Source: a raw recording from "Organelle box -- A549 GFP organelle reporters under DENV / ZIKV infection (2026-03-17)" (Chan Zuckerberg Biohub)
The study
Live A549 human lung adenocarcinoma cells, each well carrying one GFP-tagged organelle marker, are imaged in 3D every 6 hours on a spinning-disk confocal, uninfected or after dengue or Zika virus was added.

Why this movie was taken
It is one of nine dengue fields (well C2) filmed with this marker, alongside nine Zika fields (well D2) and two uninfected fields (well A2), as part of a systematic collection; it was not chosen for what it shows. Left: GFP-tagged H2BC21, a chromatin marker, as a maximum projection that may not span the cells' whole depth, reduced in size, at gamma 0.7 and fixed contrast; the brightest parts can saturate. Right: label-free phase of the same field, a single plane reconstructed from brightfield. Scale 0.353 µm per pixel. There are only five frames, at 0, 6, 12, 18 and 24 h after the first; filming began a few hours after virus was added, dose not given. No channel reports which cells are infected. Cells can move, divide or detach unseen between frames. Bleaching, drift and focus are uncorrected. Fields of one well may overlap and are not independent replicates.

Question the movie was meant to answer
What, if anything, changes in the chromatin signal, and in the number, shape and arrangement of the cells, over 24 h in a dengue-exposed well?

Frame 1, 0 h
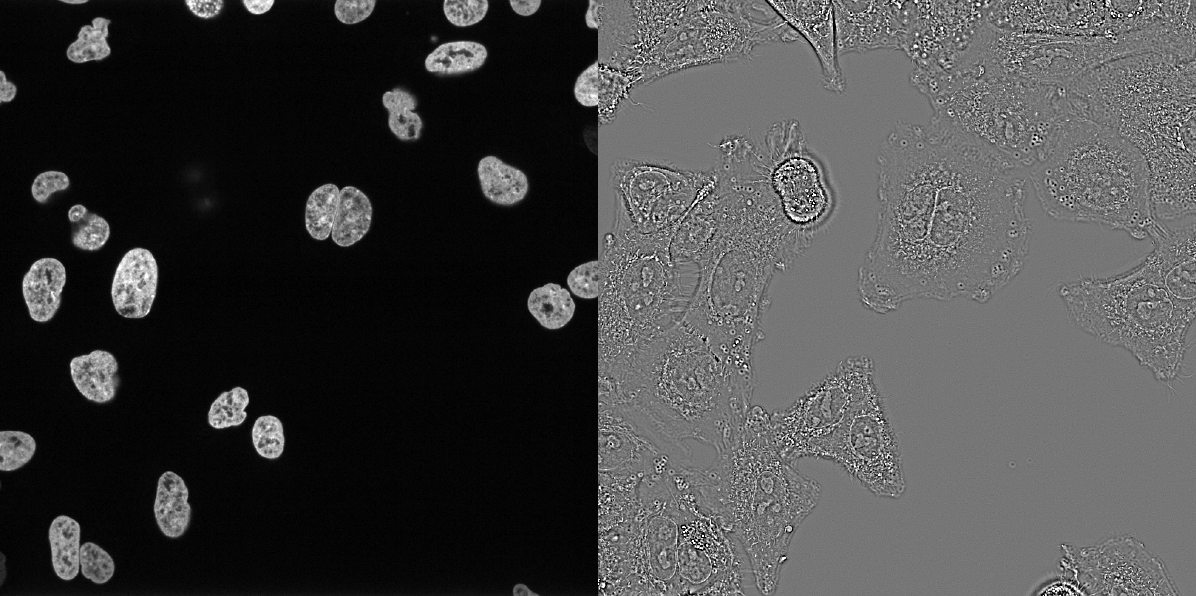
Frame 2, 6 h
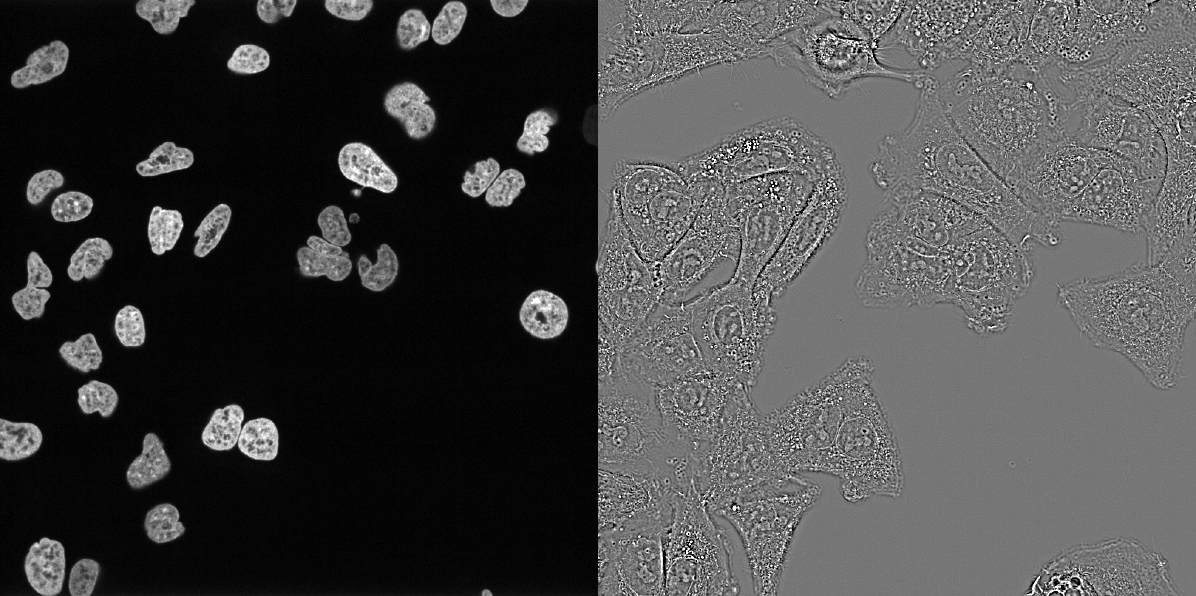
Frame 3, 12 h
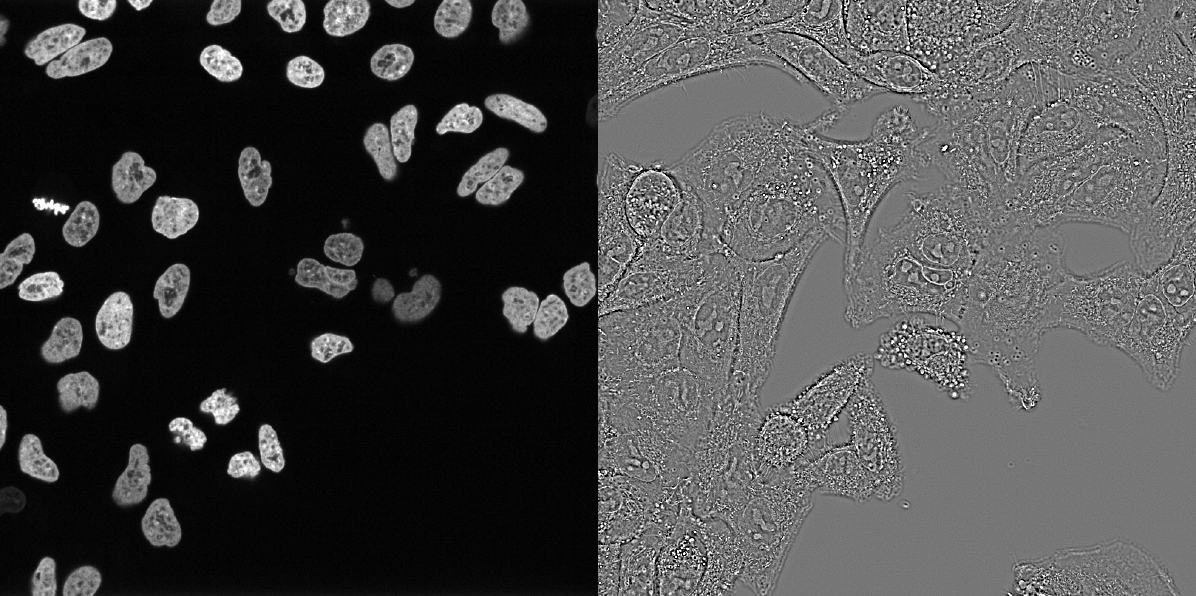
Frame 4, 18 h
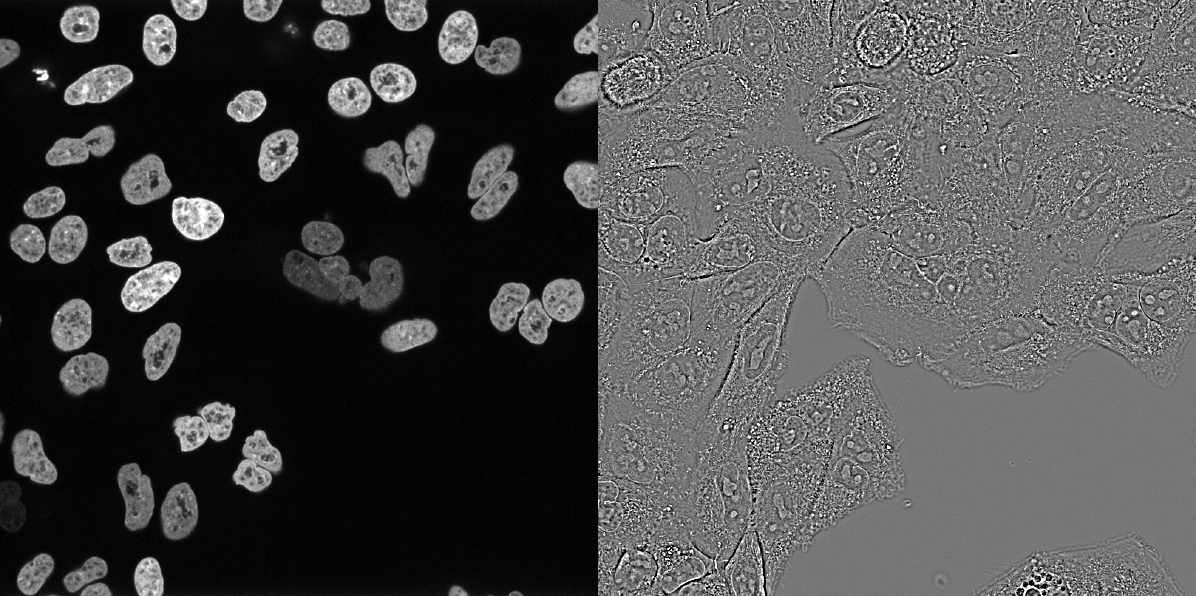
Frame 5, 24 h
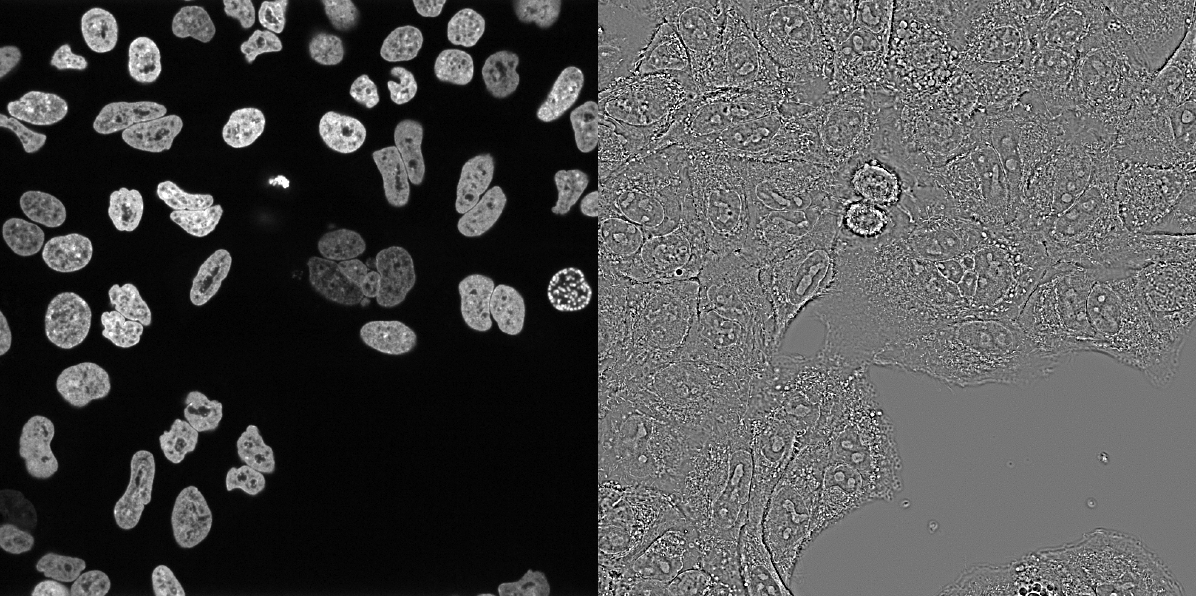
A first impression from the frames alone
An apparently divided cell becomes one again within 6 h. Seen: at 12 h a compact granular part and a flatter part, each with dim nuclei, are separated by a beaded border. At 18 h the nuclei touch, with no border visible between them. Known: daughters of multipolar mitoses can re-fuse through persistent bridges. Inference: either a bridge stayed open for hours and reopened, or the parts fused anew. A virus-driven fusion is less favoured, because the dengue envelope fuses at the low pH of endosomes. Overlapping thin cells could also hide a border in single-plane phase.

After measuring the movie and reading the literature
Parted nuclei in one cell family touch again
After an abnormal division that was not itself filmed, two groups of nuclei from one cell lay about 5 micrometres apart and were touching again by the next frame; the cell had probably never finished splitting, a known outcome in cancer cells, but no membrane marker shows whether it is one cell or two.

The decisive tests cannot be run: no channel shows membrane, midbody or cytoplasmic continuity, and the two substitutes came out uninformative. What follows rests on one event in one of six movies.

At 0 h the cell is alone on bare substrate with two large abutting nuclei. By 6 h an unseen mitosis has left five dim, lobed nuclei and micronuclei. Their summed chromatin signal, 1227, matches the parent's 1239, so both later 'cells' very probably come from that parent. About 29% lies in the right-hand group, an unequal split that suits a faulty, perhaps multipolar, division (inference).

Seen: the gap between left and right nuclear groups is 1.1 µm at 6 h, 5.1 µm at 12 h and zero at 18 and 24 h, the nuclei being followed by shape and nucleoli. Drift cannot produce that, nor averaging, as no averaging was done here. The maximum projection can make nuclei at different heights appear to touch, single-plane phase can hide a border, and 6 h sampling hides the path.

'Divided' at 12 h was never established. The beaded border is two short dark runs, weaker between them; it could not be separated from granular cytoplasm by a test that also failed on known borders, and the right half is softer in focus.

'One again' is likely but unproved. The small right nucleus is flattened against left nuclei, and the line between them resembles that in the 0 h binucleate cell. A granule ring partly surrounds the group at 24 h. Against this, two abutting nuclei in an uninfected island, apparently in separate cells, give the same phase and GFP values, and their border is faint at 18 h, although the other borders there are broad and dark. Nuclear contact is therefore not proof of a shared cytoplasm. In another dengue field a linked chromatin mass ended as two groups with a border.

The simplest account remains incomplete cytokinesis with furrow regression, about 40%; two still-separate cells 30%; a cell that only stretched 25%; fusion after full division 5%. A short chromatin spur pointing to the border hints at a chromosome bridge, which can cause regression.

This is in print: chrysotile-treated lung carcinoma and RPE-1 cells regressed into one multinucleate cell 4-16 h into cytokinesis, some after the bridge seemed resolved; untreated cancer lines fail cytokinesis at 0.3-0.4%. The event was seen in none of five other movies, infection is unreported, and no paper accompanies the record, so it says nothing about dengue. Membrane and midbody markers at minute intervals would decide it.

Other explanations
1. Two cells still separate, border hidden by overlap or focus (about 30%). For: phase is one plane; right half softer at 12 h; a line also runs between the top nucleus and the rest at 18 h; in uninfected1_4 one sister pair's border is faint at 18 h and its nuclei abut at 24 h with the same interface values. Against: flat three-way nuclear contacts at both 18 and 24 h, no dark border seen between the groups.
2. Never divided, only stretched (about 25%). For: at 6 h the groups are 1.1 µm apart with no clear border; 12 h border not separable from texture. Against, by eye: beads at both ends of the midline and a notch at the lower margin.
3. Complete abscission, then fusion of sisters (about 5%, including any dengue-driven fusion at about 1%). For: reported in chrysotile-treated cells. Against: abscission not shown; both parts come from one cell; infection state unknown; dengue envelope fusion needs low pH (established knowledge).
4. Drift or identity swap: rejected; gaps are within-frame and dimness and shapes identify the group.

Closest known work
NEAREST: PMC4891019 (opened at matched passages): chrysotile-treated LC-HK2 lung carcinoma and RPE-1 cells. About 20% of cells in mitosis regressed to one multinucleate cell after 4 to 16 h in cytokinesis; sometimes the bridge seemed resolved, yet daughters approached and fused; multipolar divisions of multinucleate cells often ended in fusion. Same: apparent source, timing and outcome. Differs: fibres rather than virus, frequent imaging. Left as new: nothing beyond one possible instance in an A549 dengue-exposed well.
PMC6721694 (opened): heat-stressed MGC-803 and MCF-7; in controls, spontaneous cytokinesis failure 0.3-0.4% and cell-pair fusion 0.2-0.4%; cites bridges retracting separated cells into a binucleate cell after X-rays. Differs: stimulus, cells.
PMC4718638 (opened): chromosome bridges delay abscission or cause furrow regression. Differs: study of bridges, no such sequence in the passages read.
PMC5438690 (opened, no matching passage; abstract: more binucleate cells in spheroids).
PMC5180086 (not opened): Zika and mitosis abnormalities in neural progenitors; different virus and cells.

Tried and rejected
Lowest-cost dark-path border test: not discriminating; known borders overlap the texture null. Nuclear-interface test with controls: not discriminating across 269 watershed interfaces, and an uninfected pair apparently in two cells gives the same values; the segmentation missed some of this cluster's hand-drawn interfaces. Phase-texture rings at 12 h, 39 and 38 left against 29 right: confounded by focus. Whole-field phase correlation: implausible shifts up to 233 px, not used. First measurement script failed and was rerun. Continuous chromatin bridge at 12 h: only a short spur. My earlier reading that uninfected sisters always keep broad dark borders was too strong: one pair's border is faint. A dengue cytokinesis/syncytia search showed no precedent in the returned titles.

